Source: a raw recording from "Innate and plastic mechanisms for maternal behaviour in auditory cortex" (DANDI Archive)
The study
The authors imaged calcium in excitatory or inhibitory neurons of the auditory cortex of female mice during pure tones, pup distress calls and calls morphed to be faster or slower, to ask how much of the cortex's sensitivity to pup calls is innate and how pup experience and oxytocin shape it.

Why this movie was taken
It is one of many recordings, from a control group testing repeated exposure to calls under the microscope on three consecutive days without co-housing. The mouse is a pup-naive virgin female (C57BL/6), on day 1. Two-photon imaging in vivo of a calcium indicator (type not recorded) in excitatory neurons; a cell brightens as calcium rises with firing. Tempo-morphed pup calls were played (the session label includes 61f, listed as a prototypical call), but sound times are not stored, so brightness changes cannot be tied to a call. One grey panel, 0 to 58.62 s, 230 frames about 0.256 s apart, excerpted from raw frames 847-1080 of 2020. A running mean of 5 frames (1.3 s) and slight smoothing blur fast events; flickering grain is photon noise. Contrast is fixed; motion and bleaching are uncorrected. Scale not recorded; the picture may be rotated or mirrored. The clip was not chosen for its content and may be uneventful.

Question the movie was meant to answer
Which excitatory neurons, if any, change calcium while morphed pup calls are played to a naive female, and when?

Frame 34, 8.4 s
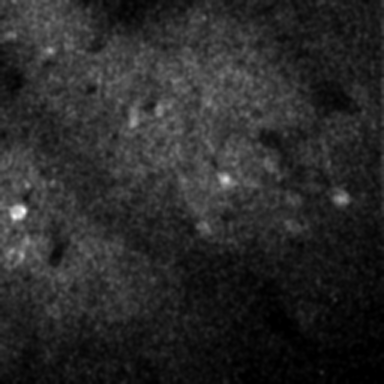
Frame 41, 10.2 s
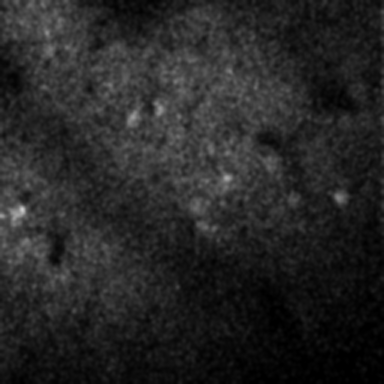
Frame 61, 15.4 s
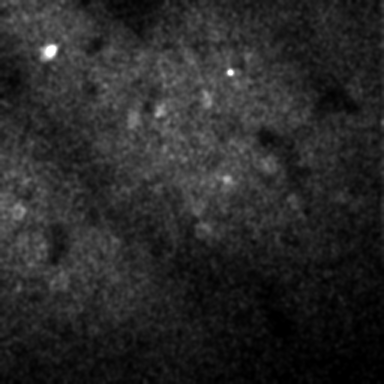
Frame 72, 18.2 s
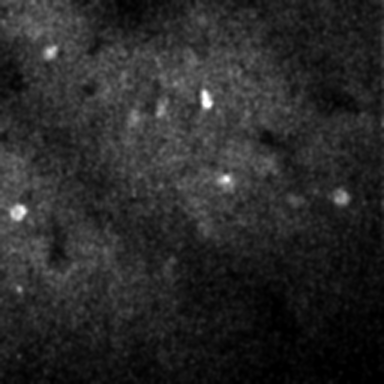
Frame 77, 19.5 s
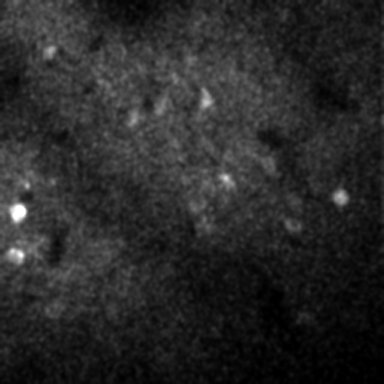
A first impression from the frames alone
The same neuronal set is recruited together at multiples of about 10.2 s. Seen: the same members brighten together at about 9.0, 19.2, 39.7 and 49.9 s, and only a faint echo appears near 29.7 s. Steady cells stay steady and there is little sideways slide during the rises. Established: common input raises somatic and neuropil calcium together. Inference: the fixed slots look like an external clock such as regular playback, with one ineffective stimulus or a failed response. Spontaneous events or regular body movements could also do this. Four events in one clip are few, and the period was noticed after the fact.

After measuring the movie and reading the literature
Three neurons flash together on a 10-second grid
In one minute of recording from the auditory cortex of a mouse that had never met pups, the same three neurons lit up together four times on a regular 10.2-second grid and almost failed at the one grid point in between; sound playback could explain this, but the sound times are missing and five other recordings did not show it.

Two things are missing first. Sound times are not stored, so no response can be tied to a call, and the repeat test failed: none of 5 other movies shows the pattern significantly, including the same field on the same day (0 of 5 slots, p = 0.22 at any phase).

What is seen is nevertheless clear. Three cells of the 27 active cells or structures, two on the left flank and one near the isolated far-side cell, brighten together at raw frames near 881, 921, 1000 and 1041. At the slot between, 960, they give an echo (dF/F 0.22-0.34 against 0.65-2.09). A fourth structure joins at 3 of 5 slots. A blind detector finds no other moment at which four structures start together. After local background subtraction all 12 events remain, and cells picked from two events reappear in the other two. The reader's bright margin cell is not a specific member, and a core cell at (51,312) had not been named.

The rhythm is 39.9 frames. Four random moments fit a 40-frame grid this well with p = 0.0001, or any period from 25 to 60 frames with p = 0.003. Recordings of 2020 and 1220 frames equal 50 or 30 blocks of 40 plus 20, which suggests a trial clock, although the 910-frame tone recording does not fit and I noticed this after the period was proposed. I therefore put sound-evoked recruitment at about 70%: inferred, not shown.

Several measurements speak against a simple story. All active cells pooled do not lock (p = 0.23). In the same-field movie two of the cells rise together once off this phase. The dark corner gains up to about one grey level at all four events (z 3.2), probably scattered light from active tissue; it is far too small to produce the cell events. A 2 px slide follows the second onset, so movement or arousal remains open. The running mean blurs onsets by up to 1.3 s, so exact simultaneity is untested, but it cannot create a 10 s period. The excerpt shows five grid points only.

Reproducible, sound-specific assemblies in awake auditory cortex are known (PMC9534770), as is sparse variable recruitment (PMC12685297). The source abstract reports tuned sensitivity to calls in naive females; the paper could not be opened. What remains is one neat instance: three cells, four of five slots, one movie. Whether the weak slot was a different tempo or a failed trial is untested.

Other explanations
1) Sound-triggered movement or arousal: about 13%. For: broad faint brightening of flank neuropil, 2 px slide after onset 2. Against: no such slide at the other three events; few cells. Behaviour not recorded here.
2) Spontaneous ensemble, on a grid by chance or by an intrinsic slow rhythm: about 13%. For: 0 of 5 repeats, only four events, and two of the cells co-fire off phase in rec_15980686. Against: p = 0.0001 to 0.003.
3) Focus or motion artefact: about 3%. For: dips in pattern similarity near events 1 and 2 (plot). Against: mean similarity is not lower in event windows (0.706 to 0.710, 0.703 to 0.698, 0.683 to 0.694, 0.691 to 0.699); ring subtraction leaves the events.
4) Uniform light change: about 1%. For: dark corner z 3.2, which the first reader's refutation rule would count if that area is calcium-insensitive. Against: about one grey level cannot make dF/F of 0.65-2.09 in single cells, and local background subtraction leaves all 12 cell events; scattered neuropil light is the simpler reading (inference).

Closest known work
Nearest opened: PMC9534770 (passages). Same: sounds evoke reproducible, stimulus-specific assemblies in awake mouse auditory cortex, distinct from ongoing ones. Differs: sound times known, many sounds; not morphed pup calls in a naive female. What is left as new is only this instance: three cells at 4 of 5 grid points in one clip.
PMC12685297 (opened, passages): repeats of one sound recruit varying sparse ensembles. Differs: tones and optogenetics; the set here is more repeatable over four events.
PMC10372447 (opened, passages): clusters of co-responding layer 5 cells to tones and vocalisations.
PMC8387235 (opened, passages): virgin auditory cortex responses to pup calls by single units and photometry, growing with co-housing.
PMC9905016, PMC13326863 (abstracts only): sound-evoked movement and cortical activity.

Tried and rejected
Pooled lag autocorrelation: nothing at 40 (-0.01), best lag 80 (0.106). Pooled phase test: p 0.23. Event-map correlations between slots were modest (0.00 to 0.35), since other cells and noise vary. First split-half mask at threshold 25 was too loose, admitting dozens of noise regions; threshold 40 used instead. A pre-clip event near raw 840 was looked for: (20,254) starts at z 2.3 and falling, (8,35) at 1.5, but the other two at 0.1 and 0.9, so inconclusive. Same-field movie folded at every phase: p 0.22. Processing: a 5-frame running mean blurs onsets by up to 1.3 s and can make near events look simultaneous, but cannot create a 40-frame period; per-movie contrast is fixed and cannot create timing; the excerpt limits the count to 5 grid points and could flatter regularity by luck.

